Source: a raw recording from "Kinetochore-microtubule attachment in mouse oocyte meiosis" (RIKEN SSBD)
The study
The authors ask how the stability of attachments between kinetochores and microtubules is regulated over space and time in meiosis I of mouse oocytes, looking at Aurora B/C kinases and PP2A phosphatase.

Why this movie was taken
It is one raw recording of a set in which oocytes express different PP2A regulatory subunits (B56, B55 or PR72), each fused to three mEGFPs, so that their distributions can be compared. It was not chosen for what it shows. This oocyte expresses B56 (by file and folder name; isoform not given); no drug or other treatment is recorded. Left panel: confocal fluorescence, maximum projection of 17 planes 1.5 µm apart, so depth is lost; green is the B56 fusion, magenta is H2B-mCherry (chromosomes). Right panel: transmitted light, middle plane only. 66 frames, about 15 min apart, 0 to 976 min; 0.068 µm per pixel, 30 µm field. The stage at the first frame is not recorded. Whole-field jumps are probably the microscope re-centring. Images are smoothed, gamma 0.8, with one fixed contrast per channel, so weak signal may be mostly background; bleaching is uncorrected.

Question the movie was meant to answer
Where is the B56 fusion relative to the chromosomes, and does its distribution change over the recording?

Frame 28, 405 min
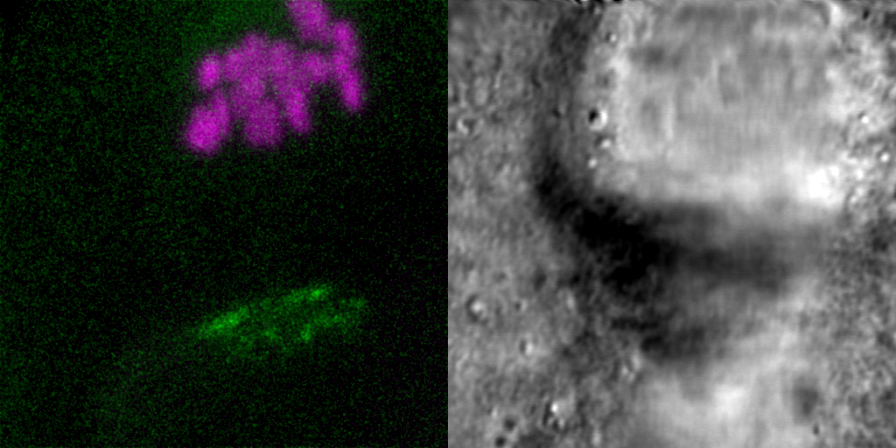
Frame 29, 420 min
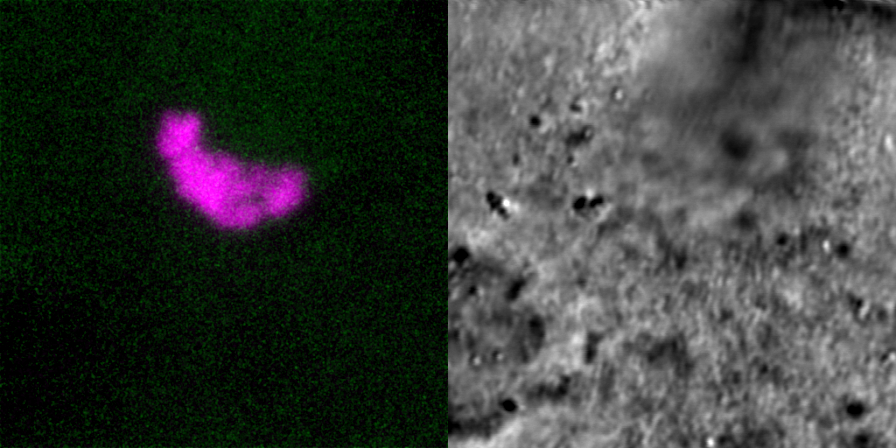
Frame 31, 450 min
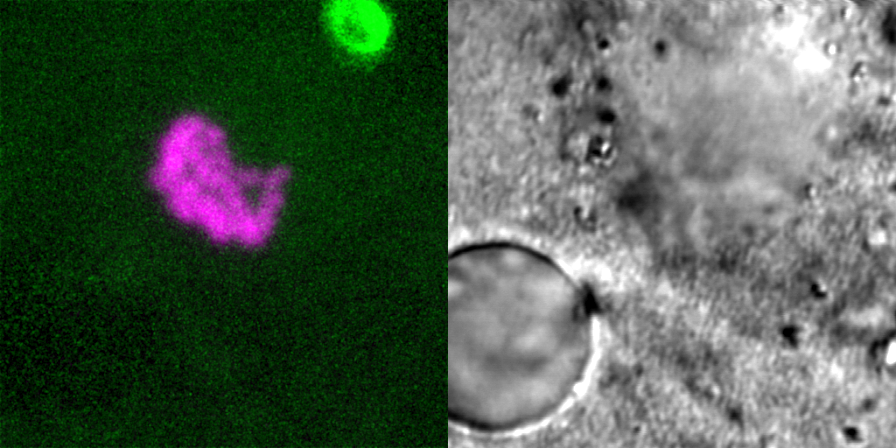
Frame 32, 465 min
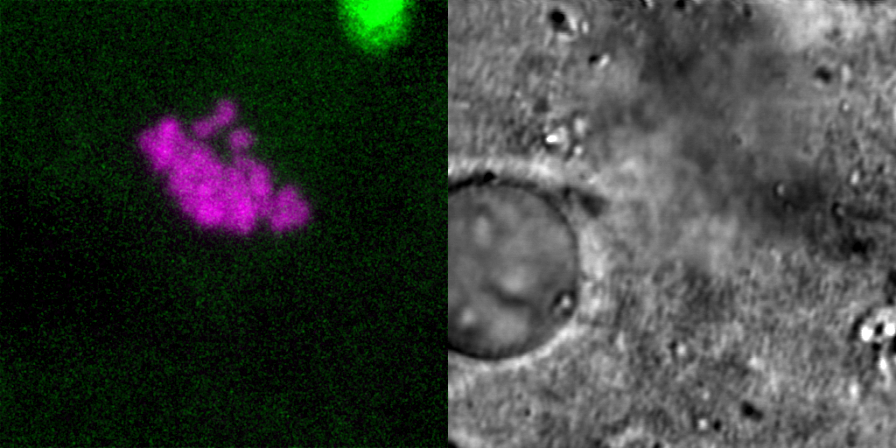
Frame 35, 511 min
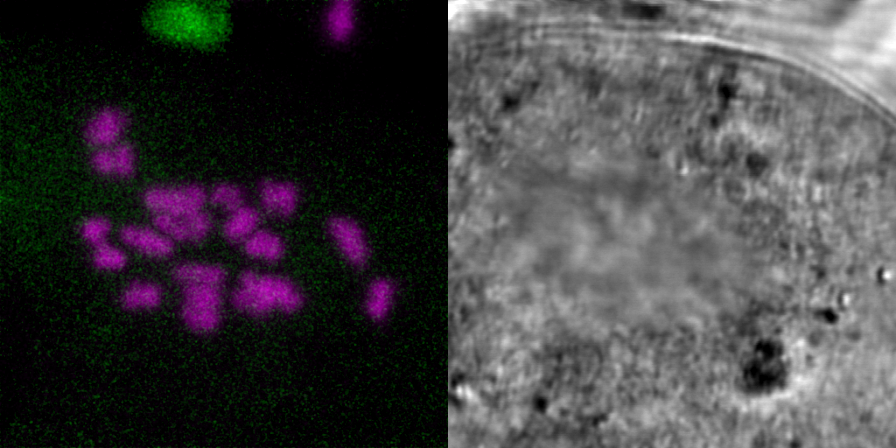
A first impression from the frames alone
B56 appears abruptly on midzone-like strands and then becomes the brightest structure in the oocyte, changing from ring to filled body to flattened body. Seen: at 390 min only a faint polar streak is present. At 405 min bright parallel strands about 11 µm wide lie some 10 µm from the chromosomes. At 450 min the signal is a ring, at 465 min a filled body, and at 496-511 min a flattened body at the oocyte margin. A trace remains at the field edge at 526 min. Known: MKLP1 passes from midzone to midbody in mouse oocytes, and human B56 proteins bind Cyk4. Inference: B56 is loaded onto the central spindle within 15 min of anaphase. The hollow-to-filled change could be furrow closure, a change of viewing angle, or filling of a midbody that holds B56 after division.

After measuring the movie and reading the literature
Phosphatase subunit B56 marks the oocyte division bridge
In three of four filmed mouse egg cells, a tagged phosphatase subunit called B56 formed a bright compact body, apparently at the bridge to the first polar body, and in two of these it was first seen as strands just after the chromosomes began to separate.

The tests that would settle this could not be run: no microtubule or midbody marker was imaged, there is no tag-only control, and only projections were available. What follows is a localisation seen in a few oocytes; cause and function are untested.

Just before anaphase the B56 fusion is weak in this oocyte, with a small speck near one pole. One frame later the chromosome signal in view has halved, as expected when one homologue set leaves the field, and a spindle-wide band of strands lies about 16 µm from the remaining set. From 450 min a compact body about 5 µm across appears near the oocyte margin: a ring, then filled, then flattened. It is still at the field edge near 540 min.

Of four B56 oocytes, three show such a body and two show strands first. L6 repeats the sequence, and its bar-shaped body lies between oocyte chromosomes and those on the polar body side. L19 shows a curved band for about four hours, thinning with time, with no strand stage. L2 shows no body, but is noisy and lacks 21 frames. In L19, with both sets visible 12 µm apart, the space between them has no extra B56, so loading followed the very start of anaphase in that one oocyte.

The best explanation is accumulation on the central spindle and compaction into the midbody as the furrow closes. The match is to MKLP1-GFP in mouse oocytes, which passes from midzone to a ring-and-cap midbody. Continuity from strands to body is inferred, since the field misses the steps between. The filling of the ring is not shown: pixels are clipped, the edge cuts the body, and projection can fill a ring. Viewing angle is the simplest cause, but L6 was out of view when a ring stage could have occurred.

Specificity is barely tested. One B55 oocyte has no such body at its single useful frame; the PR72 movie stops too early.

The biology is expected. Worm oocyte B56 moves to the anaphase central spindle (the nearest paper), and human B56 sits at the midbody like Cyk4. What I did not find in print is B56 on the mouse oocyte midzone and midbody for so long. The readable part of the source, its abstract, speaks only of kinetochores; its Figure S3A could show this, but I could not see it. I call it a new case of a known kind. The decisive test is live B56 with MKLP1 or RACGAP1, a tag-only control, and a B56 mutant unable to bind LxxIxE motifs.

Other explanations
1) Tag artefact or trapping of any 3mEGFP fusion in the midbody: about 20%. Against: discrete strands in 2 oocytes; no comparable body in B55 frame 38. For: no tag-only control, one informative B55 frame in one oocyte, unknown expression levels and separate contrast per movie. 2) Spindle pole or cortical structure, like the earlier polar streak: about 4%. Against: the set had halved, the band is spindle-wide, and the L6 body lies between two sets. 3) Polar body debris or autofluorescence: about 3%. Against: ordered strand-to-body sequence in 2 oocytes and similar size in both. 4) Real furrow closure or filling of a hollow body as the cause of the shape change: about 40% as contributor; not separable here from viewing angle, projection and clipping. 5) Recruiter: Cyk4 or KIF4A, both reported B56 partners, or another protein; undecidable from these movies.

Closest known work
Nearest opened: PMC7787666, C. elegans oocyte meiosis I: B56 PPTR-1/PPTR-2 and PP2A scaffold pass from midbivalent to central spindle in anaphase, dependent on the BUB-1 LxxIxE motif; scaffold signal gone by late anaphase I. Same: B56 on the female meiotic central spindle. Differs: worm, and no lasting midbody described in the passages read. PMC5586252 (opened): HeLa, PP2A A subunit and B'gamma1 at midbody dark zone and bulge like Cyk4, Plk1-dependent Cyk4 binding. Same: B56 at midbody. Differs: mitosis. PMC10654508 (opened): mouse oocyte midbody; MKLP1-GFP from anaphase midzone to ring and cap. Same: cell, stages, shape. Differs: the passages returned do not mention PP2A or B56. PMC4274259 (not available): KIF4A and PP2A-B56 at the human anaphase central spindle, known only as cited in checks. PMC7041678 (opened) cites that result. PMC12357305 (opened): review naming KIF4A as a central-spindle B56 partner; its meiosis passages read cover centromeres and kinetochores. PMC7072534 (opened): review of PP2A-B56 in mouse oocytes; no hit for midbody, midzone or central spindle. Left as new: the mouse oocyte, and visibility of the body for about 90-240 min.

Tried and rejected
Measurements against the reading: L2 frames 33 and 35 show chromosomes spread across the field and no bright body (smoothed maxima 101 and 108 display units; strip means 14-42, no narrow peak), though signal to noise is low and 21 frames are missing. L19 shows no strands, in projection its band overlaps chromosomes (distance 0 in frames 34-37), and it thins from 8.1 to 1.1 µm², against a stable body. Body absent from the field in L13 frame 29 and L6 frames 25-30, so continuity from strands to body is inferred.
Rejected: ring-to-filled as a measured change (clipping 24-29%, edge cut, projection). Rejected: PR72 L7 as a negative. B55 L3: no chromosomes in view in frames 39-42, so only frame 38 counts. Rejected: signal ending at 526 min.
Data handling: maximum projection loses depth, so position between sets in z is not shown and overlapping planes can fill a ring; fixed contrast clips the body and can also fill it; recentring crops it and makes it seem to come and go. None of these would by itself create a bright 5 µm body or the strands, which recur in separate movies.

